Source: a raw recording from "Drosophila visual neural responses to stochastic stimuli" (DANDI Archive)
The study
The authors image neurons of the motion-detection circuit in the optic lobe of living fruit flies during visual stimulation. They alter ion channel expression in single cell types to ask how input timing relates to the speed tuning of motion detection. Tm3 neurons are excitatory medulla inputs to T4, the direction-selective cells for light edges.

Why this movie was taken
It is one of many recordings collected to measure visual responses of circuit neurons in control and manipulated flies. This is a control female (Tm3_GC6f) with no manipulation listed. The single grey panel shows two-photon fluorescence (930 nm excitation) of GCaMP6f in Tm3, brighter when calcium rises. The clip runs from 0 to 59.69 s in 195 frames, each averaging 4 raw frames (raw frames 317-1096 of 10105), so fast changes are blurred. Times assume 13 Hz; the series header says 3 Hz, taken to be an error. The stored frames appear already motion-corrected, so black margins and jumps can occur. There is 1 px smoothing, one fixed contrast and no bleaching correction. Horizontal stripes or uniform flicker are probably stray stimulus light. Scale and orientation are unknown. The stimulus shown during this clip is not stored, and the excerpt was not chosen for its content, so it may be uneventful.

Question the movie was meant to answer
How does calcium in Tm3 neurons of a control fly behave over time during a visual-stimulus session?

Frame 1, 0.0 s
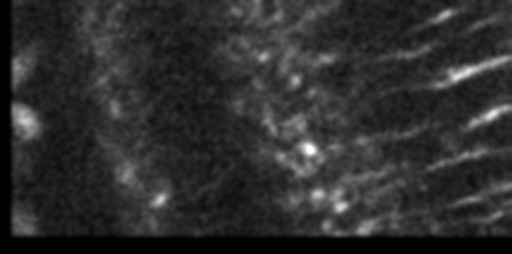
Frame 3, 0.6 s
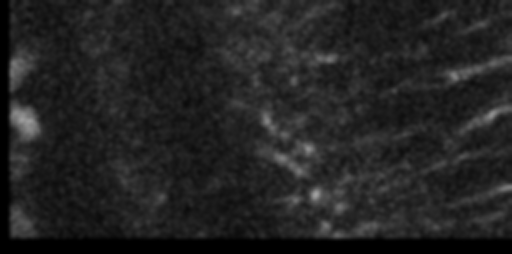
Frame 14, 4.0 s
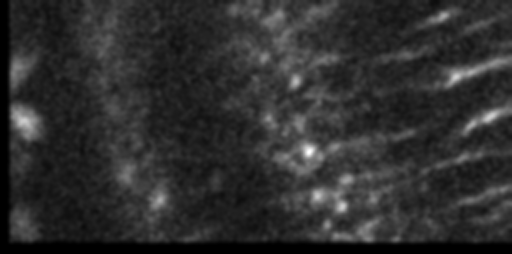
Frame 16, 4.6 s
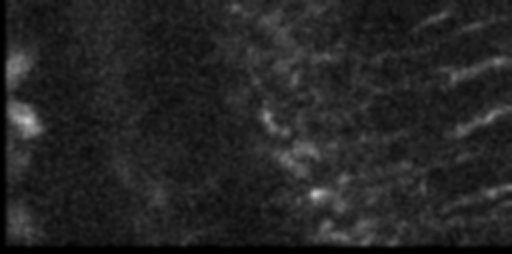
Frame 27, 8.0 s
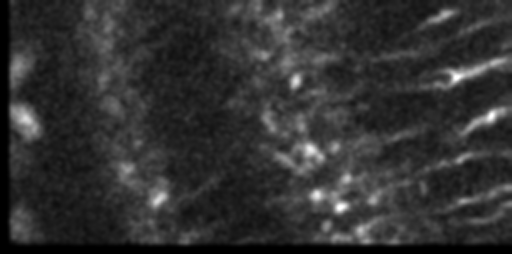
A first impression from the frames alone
A minority of inner neurites respond with the opposite sign in the short cycles, then join their neighbours in the long plateaus. Seen: at 1.5, 4.6-4.9 and 8.3-8.6 s the oblique segments and one varicosity stay bright while the other arbors fade. At 3.4, 6.8 and 10.2-11.7 s they are dim or lost while neighbours are bright. In the later plateaus (20.3, 30.5, 40.9, 59.7 s) both groups are visible together. Known: Tm3 is described as an ON cell, so uniform light should not give it two signs. Inference: the sign may depend on the stimulus, for example columns seeing different parts of the screen or a surround response, or another cell type may be labelled. The later co-activation makes pure focus switching less likely but does not exclude it.

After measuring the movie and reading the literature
Tm3 recording splits into light-on and light-off spots
In one fly's visual system, 10 of 101 measured spots brightened in all three apparent light phases while 67 brightened in all three dark phases, yet later both groups brightened together; mixed signs are known, but here their cause is untested and a small tissue shift between phases remains a possible artefact.

The main limits come first. The tests that would settle this, a structural channel or z-stack, a receptive-field map per column and the stimulus log, cannot be run here. A repeat is impossible too: 0 of 5 other movies contains the slow steps. One measurement came out against a purely neural reading: tissue position shifts slightly with the phases in all three cycles, by up to about 1.4 display pixels, and the right band's pattern changes (0.57-0.62 between phases, 0.90-0.98 within).

Tm3 is an ON input to T4, so light should raise its calcium. Early in this clip the background steps up and down about every 2 s, which I take as stray light from a full-field stimulus. The first reader saw a few oblique neurites and a varicosity stay bright while others faded. With local background subtracted, 10 of 101 spots are brighter in light in 3 of 3 cycles, 67 are brighter in dark, and 24 are mixed. Only about half of the ten are strong. Seven of ten lie at the lower-left edge of the right band. Spots are not cells, and this is one fly.

If high background is light, the minority has the sign expected of Tm3 and the majority is inverted. After about 12 s the stimulus changes; all 10 ON and all 67 OFF spots are then brighter in the active epoch tested than in quiet ones.

A focus change is the main artefact. Against it, soma and streak patterns are largely kept (0.98 and 0.87-0.90), both groups are bright just after light onset and dim just after dark onset, and active epochs contain both patterns without the dark-phase shift. For it stand the phase-locked shift and a -0.58 correlation of ON signal with position within active epochs. I give it about 15%.

The likeliest cause, at about 45%, is ordinary. Opposite-polarity ROIs have been attributed to receptive fields outside the screen (PMC8967382), and a Tm3 study kept only positively correlated ROIs (PMC6845231). Against it, the inverted set is here the majority, ON spots lack strong partners in other layers, and opposite signs occur close together. Another labelled cell type is the next rival, at 25%.

Averaging four frames cannot reverse 2 s phases, but the excerpt holds only three. The source paper could not be read. What is seen is a repeatable sign split; why it occurs is untested. It chiefly warns that averaging this whole field would give Tm3 the unexpected sign.

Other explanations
1. Another labelled cell type, either the ON or the OFF group (about 25%). For: oblique shape, mainly one layer edge. One soma (s4) is weakly brighter in light in 3 of 3 cycles (659/633, 594/493, 661/506), which may be background; s1 and s2 are brighter in dark in 3 of 3. Against: nominally one label. No morphology test possible.
2. Phase-locked focus shift (about 15%). For: whole-frame position differs dark minus light by -0.7, -1.4, -0.7 px in y and +0.6, +1.2, +1.2 in x (display px; half that in raw px); streaks and soma show a similar y shift. Right-band pattern correlation is 0.57-0.62 between phases against 0.90-0.98 within. In active epochs mean ON signal correlates -0.58 with streak y shift, n = 32 frames (not corrected for autocorrelation). Against: soma pattern 0.98 and streaks 0.87-0.90 across phases; both groups bright just after light onset and dim just after dark onset; active-epoch image is fitted by 0.48 light + 0.98 dark pattern, R2 0.96, without the dark-phase shift. A plane change combined with a gain change could still do this.
3. True sign difference among Tm3 cells or compartments under identical light (about 6%).
4. Local stimulus pattern of opposite contrast (about 6%): needs the log.
5. Stray light on static neurites (about 3%): local subtraction leaves the effect.

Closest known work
Nearest: PMC8967382 (opened). Same: a minority of ROIs with opposite polarity, attributed to receptive fields outside the screen. Differs: L1-L3 lamina neurons, expected sign negative; here the inverted set is the majority. It cites Fisher 2015 and Freifeld 2013, not opened.
PMC6845231 (opened). Same: Tm3 calcium, full-field flashes (5 s); ON response reported; only positively correlated Mi1/Tm3 ROIs analysed. Differs: the passages read do not show excluded ROIs or their fraction.
PMC6823504 (opened): ~13 Hz two-photon imaging with stochastic full-field light in Mi1; stimulus bleed-through subtracted. Supports the stray-light proxy only.
PMC8371135 (opened): surround of opposite polarity in CT1 and Tm9, not Tm3.
PMC5737883 (opened): tonic components in Mi1/Tm3; nothing on mixed sign.
Left as new: only the counts and the later co-activation within one Tm3 recording.

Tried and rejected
Stray-light addition: local annulus subtraction leaves the signs.
Noise: null split within dark periods gave only 84 and 89 scattered pixels; within light periods (2 cycles) 1,074 against 3, which I attribute to decay during light.
Drift was NOT rejected: my first reading that shifts were inconsistent across cycles was wrong.
Lagged regression on stray light in noise-like epochs: minority tends positive, majority negative at lag 1, but t about 1-2.7 and lag 0 positive for most ROIs of both groups; other movies mixed. Not relied on, and the lag-0 result does not support opposite signs.
ON area along the frame margin and around soma s4 was set aside as probable background.
Averaging and excerpt: 4-frame (0.31 s) averages cannot reverse 2 s phases but blur onsets. Only 3 slow cycles fall in the excerpt. Motion correction by the depositors does not remove axial motion. Max-projection or stitching: no sign of either.

